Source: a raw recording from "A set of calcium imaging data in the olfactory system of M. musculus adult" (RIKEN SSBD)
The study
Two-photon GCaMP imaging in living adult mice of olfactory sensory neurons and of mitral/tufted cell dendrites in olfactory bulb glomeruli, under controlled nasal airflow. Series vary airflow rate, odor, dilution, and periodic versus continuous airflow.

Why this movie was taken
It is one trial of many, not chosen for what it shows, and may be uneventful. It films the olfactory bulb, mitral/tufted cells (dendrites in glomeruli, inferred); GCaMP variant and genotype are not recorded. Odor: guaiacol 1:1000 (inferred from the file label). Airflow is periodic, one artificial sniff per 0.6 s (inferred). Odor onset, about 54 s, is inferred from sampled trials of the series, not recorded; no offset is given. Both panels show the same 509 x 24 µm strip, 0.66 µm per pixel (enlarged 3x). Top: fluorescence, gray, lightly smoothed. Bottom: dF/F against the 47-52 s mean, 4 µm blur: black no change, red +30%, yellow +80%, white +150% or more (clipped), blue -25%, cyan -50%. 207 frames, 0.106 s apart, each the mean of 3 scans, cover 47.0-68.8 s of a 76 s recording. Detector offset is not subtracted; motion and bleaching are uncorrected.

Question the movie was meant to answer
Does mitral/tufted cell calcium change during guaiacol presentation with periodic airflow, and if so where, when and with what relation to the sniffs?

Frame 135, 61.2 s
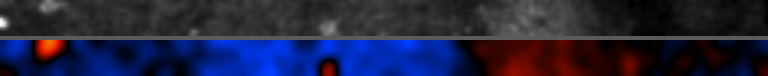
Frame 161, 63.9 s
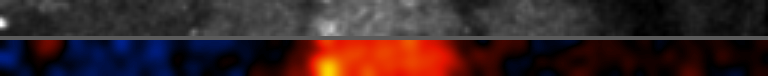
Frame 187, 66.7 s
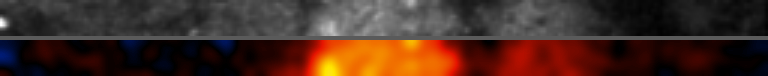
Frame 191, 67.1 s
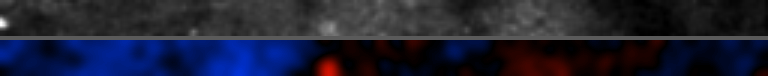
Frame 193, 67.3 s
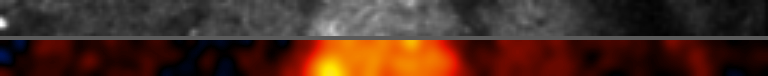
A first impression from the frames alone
One strong responder falls silent after presumed odor end, then restarts sniff-paced bursts that grow and persist, while the other does not. Seen: both glomeruli reach about 150% or more during guaiacol and collapse by 61.2 s. Only the middle one restarts, at about 10% (62.0 s), 40%, 53% and 57% (63.8 s), then 55-65% on each sniff to about 68.6 s, with near-baseline troughs. The farthest one stays near -10% and recovers only its ordinary rhythm. Established: clearing odor gives falling concentration, so simple washout should shrink the bursts. Inference: the silence plus growth needs recovery from suppression or receptor desensitization on top of residual odor, a lasting gain change in the airflow response, or a delayed ligand such as a nasal enzyme product of guaiacol acting on one receptor. A second small odor pulse from dead volume could also do it if this receptor is much the more sensitive.

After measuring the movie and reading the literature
One glomerulus restarts sniff-locked bursts after odor ends
In one trial, after a strong smell response ended, one patch of a mouse's olfactory bulb went nearly quiet for about two sniffs and then abruptly resumed sniff-by-sniff activity at about twice its pre-odor size until the clip ended, while an equally strong neighbouring patch only slowly regained its normal rhythm.

This is one trial, and the tests that would show the cause (odor trace, repeats, odor-free trials, axon imaging) could not be run. The observation stands; its mechanism is untested.

Before odor, mitral and tufted cell dendrites follow each artificial sniff. Three glomerular regions (A left, B next, C middle) peak together; D peaks a quarter cycle earlier. Guaiacol strongly excites A, C and a small right-hand region E, excites B moderately, and at first suppresses D. The strong drive ends near 60.3 s.

C then falls below baseline for about two sniffs and restarts. From 62.75 s its burst amplitude exceeds its own baseline maximum in 10 of 10 sniffs, against 1/10 in A, 0/10 in B, 0/10 in D and 2/10 in E. The panel's dF/F shows the reader's peaks: 9, 42, 52, 54, then 54-61%. Drift is below half a displayed pixel and no frames repeat. Averaging three scans per frame blurs peaks in all regions alike and cannot select C; the excerpt stops at 68.8 s, so the end is unseen.

Three corrections matter. The quiet is shared by A and B while D stays rhythmic, so air kept flowing. C's restart is fast (fit 0.6 s) where A and B regain amplitude over 3-4 s, so it is not just their recovery enlarged. And C is not the only region changed: mean level stays above baseline range in D (9/10 sniffs) and E (8/10).

Timing is the one clue to the drive. C leads B in 10 of 10 late sniffs by 0.040 cycle, about 24 ms, in 6 of 12 baseline sniffs with no mean lead, and by 0.115 in 8 of 8 odor sniffs. An intermediate lead suits airflow plus weak odor better than a plain gain increase. Against this, E's phase does not lead, A is not raised, the bursts do not decay, and C's late waveform is mostly fitted by scaled baseline.

I put residual or repeated weak odor, first masked by suppression, at about 50%; a lasting airflow gain change and a circuit after-response at about 20% each; a guaiacol metabolite at about 5%. The nearest opened paper, PMC6597857, notes small immediate post-odor transients attributed to incomplete clearance. PMC13066794 describes suppression of odor-excited glomeruli and rebound of suppressed ones, which fits A, B and D but not C's return. What is left as new is the gap, the abrupt restart and ten undiminished sniffs in one glomerulus, once. The source paper could not be read.

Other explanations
1. Lasting gain change in C's airflow response: about 20%. For: no decay; waveform and map resemble scaled baseline. Against: phase shifts earlier; B, with the same baseline rhythm and also odor driven, shows none (0/10).
2. Circuit after-response or rebound in mitral/tufted cells, including release from inhibition: about 20%. For: D's rebound falls while C restarts; post-odor activity is common (PMC13066794, PMC3578271). Against: published OFF activity in mouse bulb is mostly inverted, with odor-excited glomeruli suppressed afterward; D and C do not covary after 62.7 s (r = 0.00).
3. Delayed enzyme product of guaiacol at one receptor: about 5%. For: one glomerulus, delayed, sustained; nasal conversion of other odorants is reported (PMC6395716, PMC6385289, abstracts only). Against: nothing measured here tests it.
4. Recovery from depolarization block: about 3%. Against: C answered every sniff in odor, 240-280%.
5. Motion, focus, bleaching, averaging or display artefact: about 2%.

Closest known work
Nearest: PMC6597857 (passages opened), two-photon imaging of mitral and superficial tufted cells with artificial inhalation; small transients immediately after odor attributed to incomplete clearance. Same: post-odor inhalation-locked response. What is left as new: the near-silent gap, the abrupt restart in one glomerulus, and 10 sniffs without decay, in one trial.
PMC13066794 (opened): mitral/tufted glomerular imaging; post-odor activity is inverted, odor-excited glomeruli suppressed and suppressed ones rebounding, for seconds or longer. Same: suppression of A, B and C, rebound of D. Differs: C returns to excitation.
PMC3578271 (passages opened): OFF responses in juxtaglomerular neurons and rebound after inhibition. Differs: not an odor-excited glomerulus restarting.
PMC6397952 (passages opened): mitral/tufted cells sensitive to concentration change between sniffs. Differs: no delayed restart in the passages read.
PMC5719977 (passages opened): history dependence on background odor; no such restart in the passages read.
PMC7335155 (passages opened): used only for its citation.
PMC4585128 (abstract only): habituation after 30 s of odor reflects reduced peripheral input.

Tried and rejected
Airflow pause as cause of the silence: rejected, D keeps its rhythm. Drift, saturation, repeated frames: rejected. Global brightness change: rejected, A and B do not rise with C. Overlapping-window phase errors were replaced by non-overlapping fits, with the same sign and size. My first draft read D's fall as a one-cycle drop locked to C's restart; a check shows a two-cycle decline and no later covariation, so that claim is withdrawn. Waveform regression (odor weight 0.21 in C, 0.03 in A, -0.03 in E; 12 smoothed bins) is only suggestive. Spatial pattern inside C does not discriminate. Sister trials unavailable. Searches; a check had none left.

